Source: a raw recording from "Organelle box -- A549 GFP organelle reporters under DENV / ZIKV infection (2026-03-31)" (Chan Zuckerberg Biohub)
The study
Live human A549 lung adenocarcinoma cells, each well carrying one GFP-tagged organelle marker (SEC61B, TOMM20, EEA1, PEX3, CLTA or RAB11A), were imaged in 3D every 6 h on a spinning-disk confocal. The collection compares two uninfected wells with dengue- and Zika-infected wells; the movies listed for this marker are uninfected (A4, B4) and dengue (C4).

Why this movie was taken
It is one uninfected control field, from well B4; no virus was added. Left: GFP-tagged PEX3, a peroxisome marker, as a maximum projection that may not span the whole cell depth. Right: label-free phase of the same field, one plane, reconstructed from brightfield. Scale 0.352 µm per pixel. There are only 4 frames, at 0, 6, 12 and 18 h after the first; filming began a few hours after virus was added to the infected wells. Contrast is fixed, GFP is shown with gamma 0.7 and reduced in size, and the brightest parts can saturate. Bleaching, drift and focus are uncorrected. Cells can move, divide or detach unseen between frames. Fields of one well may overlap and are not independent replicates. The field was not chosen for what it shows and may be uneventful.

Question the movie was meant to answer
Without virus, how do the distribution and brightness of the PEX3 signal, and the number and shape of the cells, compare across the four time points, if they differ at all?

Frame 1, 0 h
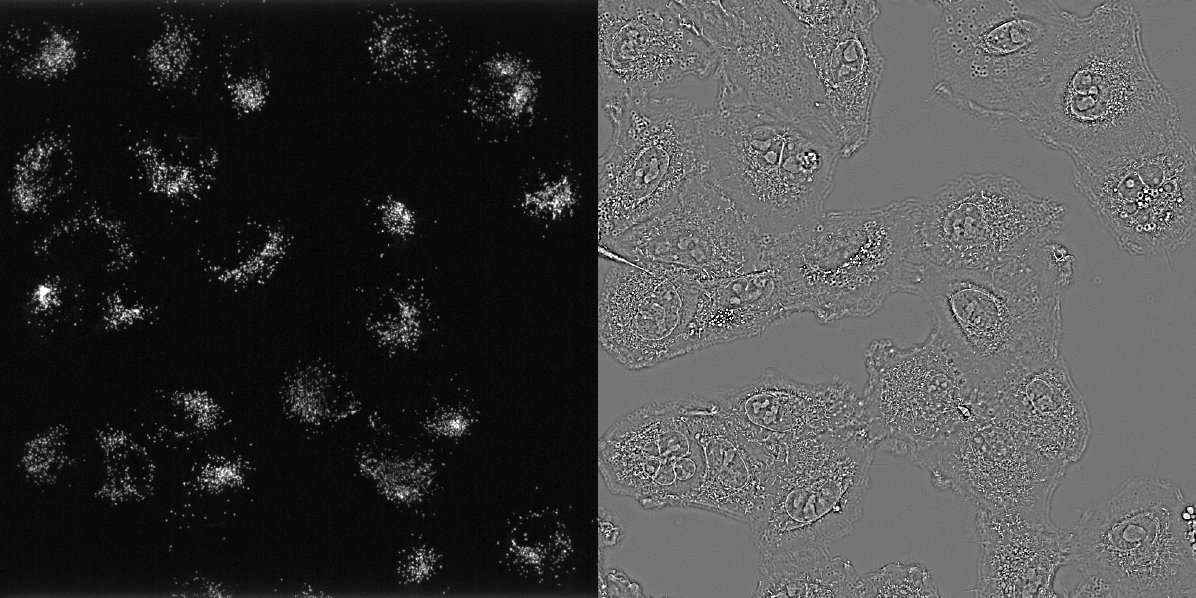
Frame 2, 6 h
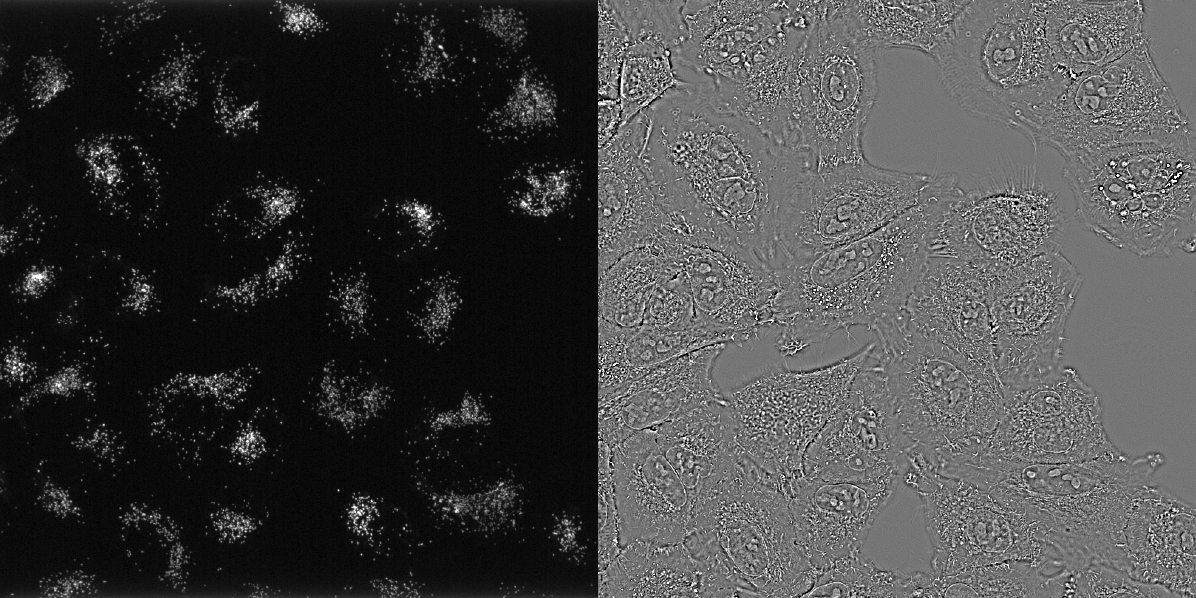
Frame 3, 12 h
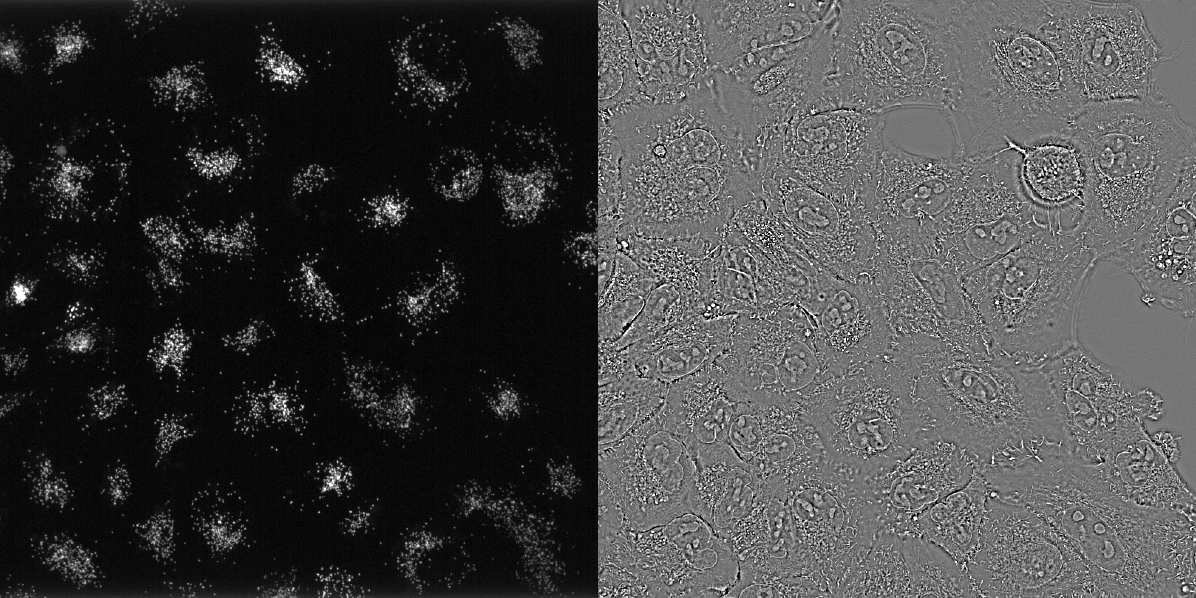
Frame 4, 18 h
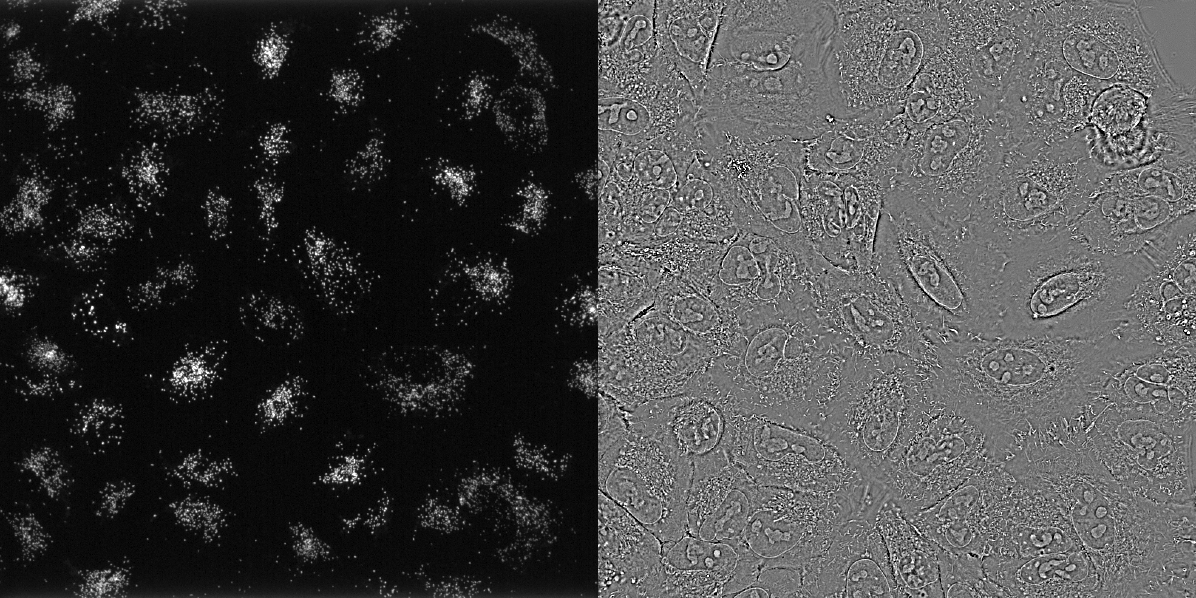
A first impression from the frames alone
A cell with very few but unusually bright, apparently enlarged peroxisomes, whose number seems to rise. Seen: at 12 h about a dozen bright puncta form a compact group. At 18 h about 30 well-separated bright puncta, nearly twice as bright as typical ones, form a partial ring, while neighbours keep many fine puncta at ordinary brightness. Known: reduced peroxisome division (for example DRP1 or PEX11β loss) gives fewer, larger peroxisomes. Inference: if a cell inherits few peroxisomes but makes PEX3-GFP at a normal rate, the same supply would load onto fewer membranes and brighten each one. The rise in count would then be recovery by growth and division, or by new formation. Clumping, high transgene expression or stress are alternatives, and identity across the 6 h gap is probable, not proven.

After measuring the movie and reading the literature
One cell with few, unusually bright peroxisomes
In one uninfected cell, out of six fields examined, the peroxisome-marker dots are few and about twice as bright as usual; whether the cell was refilling after starting with very few peroxisomes is plausible but could not be tested.

First, what could not be tested: that the cell seen at 6, 12 and 18 h is the same one, that it arose by division, and how new puncta appeared. These need tracking every few minutes, full 3D stacks and a second peroxisome marker.

What is seen is one cell, in one of six movies. At 12 h it has 18 PEX3-GFP puncta; at 18 h 26 form a partial ring, or 42 with a side group of uncertain ownership. With display gamma undone, the puncta are about twice as bright as isolated puncta elsewhere and few are clipped. No region at 12 h and 2 of 46 at 18 h had brighter median spots. The puncta are not measurably enlarged, although the measure detects a visibly enlarged population elsewhere. Simulation shows that two ordinary peroxisomes within about 0.3 µm would look like one spot nearly twice as bright, so tight pairs remain possible.

Total signal is 59 at 12 h, below the neighbours' 104-320, and 144 (ring 96) at 18 h, against 111-440. High expression is therefore unlikely. A small wedged cell in the same place at 6 h has about 15 dim, sharp puncta and a total of 21. If this is one cell, it refilled over 12 h, and continued PEX3 import into existing peroxisomes, known in mammalian cells, could explain the brightness.

Several results go against that story. By 18 h the cell is not extreme: 7 of 46 regions have fewer spots and 18 of 46 a smaller total. Spots do not brighten further after 12 h. The apparent order, brightness first and number later, depends on the detection threshold. Number and brightness are uncorrelated over 884 regions. Eleven low-content groups elsewhere did not brighten as a class, though that test also lost the target and is weak; its single hit was a poor link to a rounded cell. No other convincing case appeared in five movies. The maximum projection may omit slices, so a rounded cell could hide peroxisomes and appear to refill on flattening.

I keep refilling as the best single reading at about 40%, with different cells, projection and unresolved pairs sharing the rest. The nearest opened paper reports unequal peroxisome sharing in some mouse mammary epithelial divisions; another reports ordered, equal sharing in other lines. Only the single-cell refilling course would be new, and it is not established. The record has no paper.

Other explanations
(a) Ordinary heterogeneity, or different cells at 6, 12 and 18 h, about 27%. For: crowded field, failed registration, no population trend. Against: the rare few-and-bright look occurs at nearly the same place at 12 and 18 h.
(b) Projection or cell-height effect, about 20%. The archive's maximum projection may omit slices; a rounded cell could hide peroxisomes at 6 or 12 h and reveal them on flattening. For: the 6 h cell is small and wedged; a rounded cell in another movie shows only modest, dim puncta. Against: 6 h spots are sharp and neighbours bright, but neither excludes missing slices. It explains apparent totals and numbers more easily than 2-fold brighter separated spots.
(c) Unresolved pairs, clumps, reduced division or stress, about 13%. In simulation, two ordinary spots closer than about 0.3 µm are nearly indistinguishable in width and almost double the peak; by 0.42 µm they are wider (2.16 against 1.86 px) and dimmer. So tight pairs are not excluded.
(d) High expression: disfavoured, total not above neighbours.
(e) Clipping, gamma or noise: rejected as cause of the brightness.

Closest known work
Nearest opened: PMC12033372 (passages). Total peroxisome content is unequally apportioned in a subset of mouse mammary epithelial divisions. Same: cells can start unequal. Differs: other cell type; no follow-up of number and brightness in the passages read. What would be left as new is only the refilling time course, which is unproven here.
PMC4172262 (passages): ER-targeted PEX3 is continuously imported into pre-existing mammalian peroxisomes. Same: a way to brighten few organelles. Differs: no peroxisome-poor cell followed in the passages read.
PMC2633614 (passages): peroxisomes cluster at spindle poles in mammalian mitosis, said to give equal numbers. Differs: speaks against routine unequal sharing.
PMC9221819 (passages): review; Zellweger and PEX11β-deficient cells have fewer, enlarged peroxisomes. Differs: mutants; no enlargement seen here.
PMC6719073 (abstract opening only): peroxisome maintenance in yeast fission and inheritance mutants. Differs: yeast.

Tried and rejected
Spot fitting by least squares gave no output, replaced by peak, moment and half-maximum measures. Whole-frame registration failed. A number-brightness inverse relation was sought and not found; merging in dense cells limits this test. Following low-content groups to the next frame showed no brightening, but the method also lost the target, so it does not count as a clean negative. The one other hit was inspected and rejected. A mother cell at 0 h could not be identified. Enlargement was rejected at this resolution.

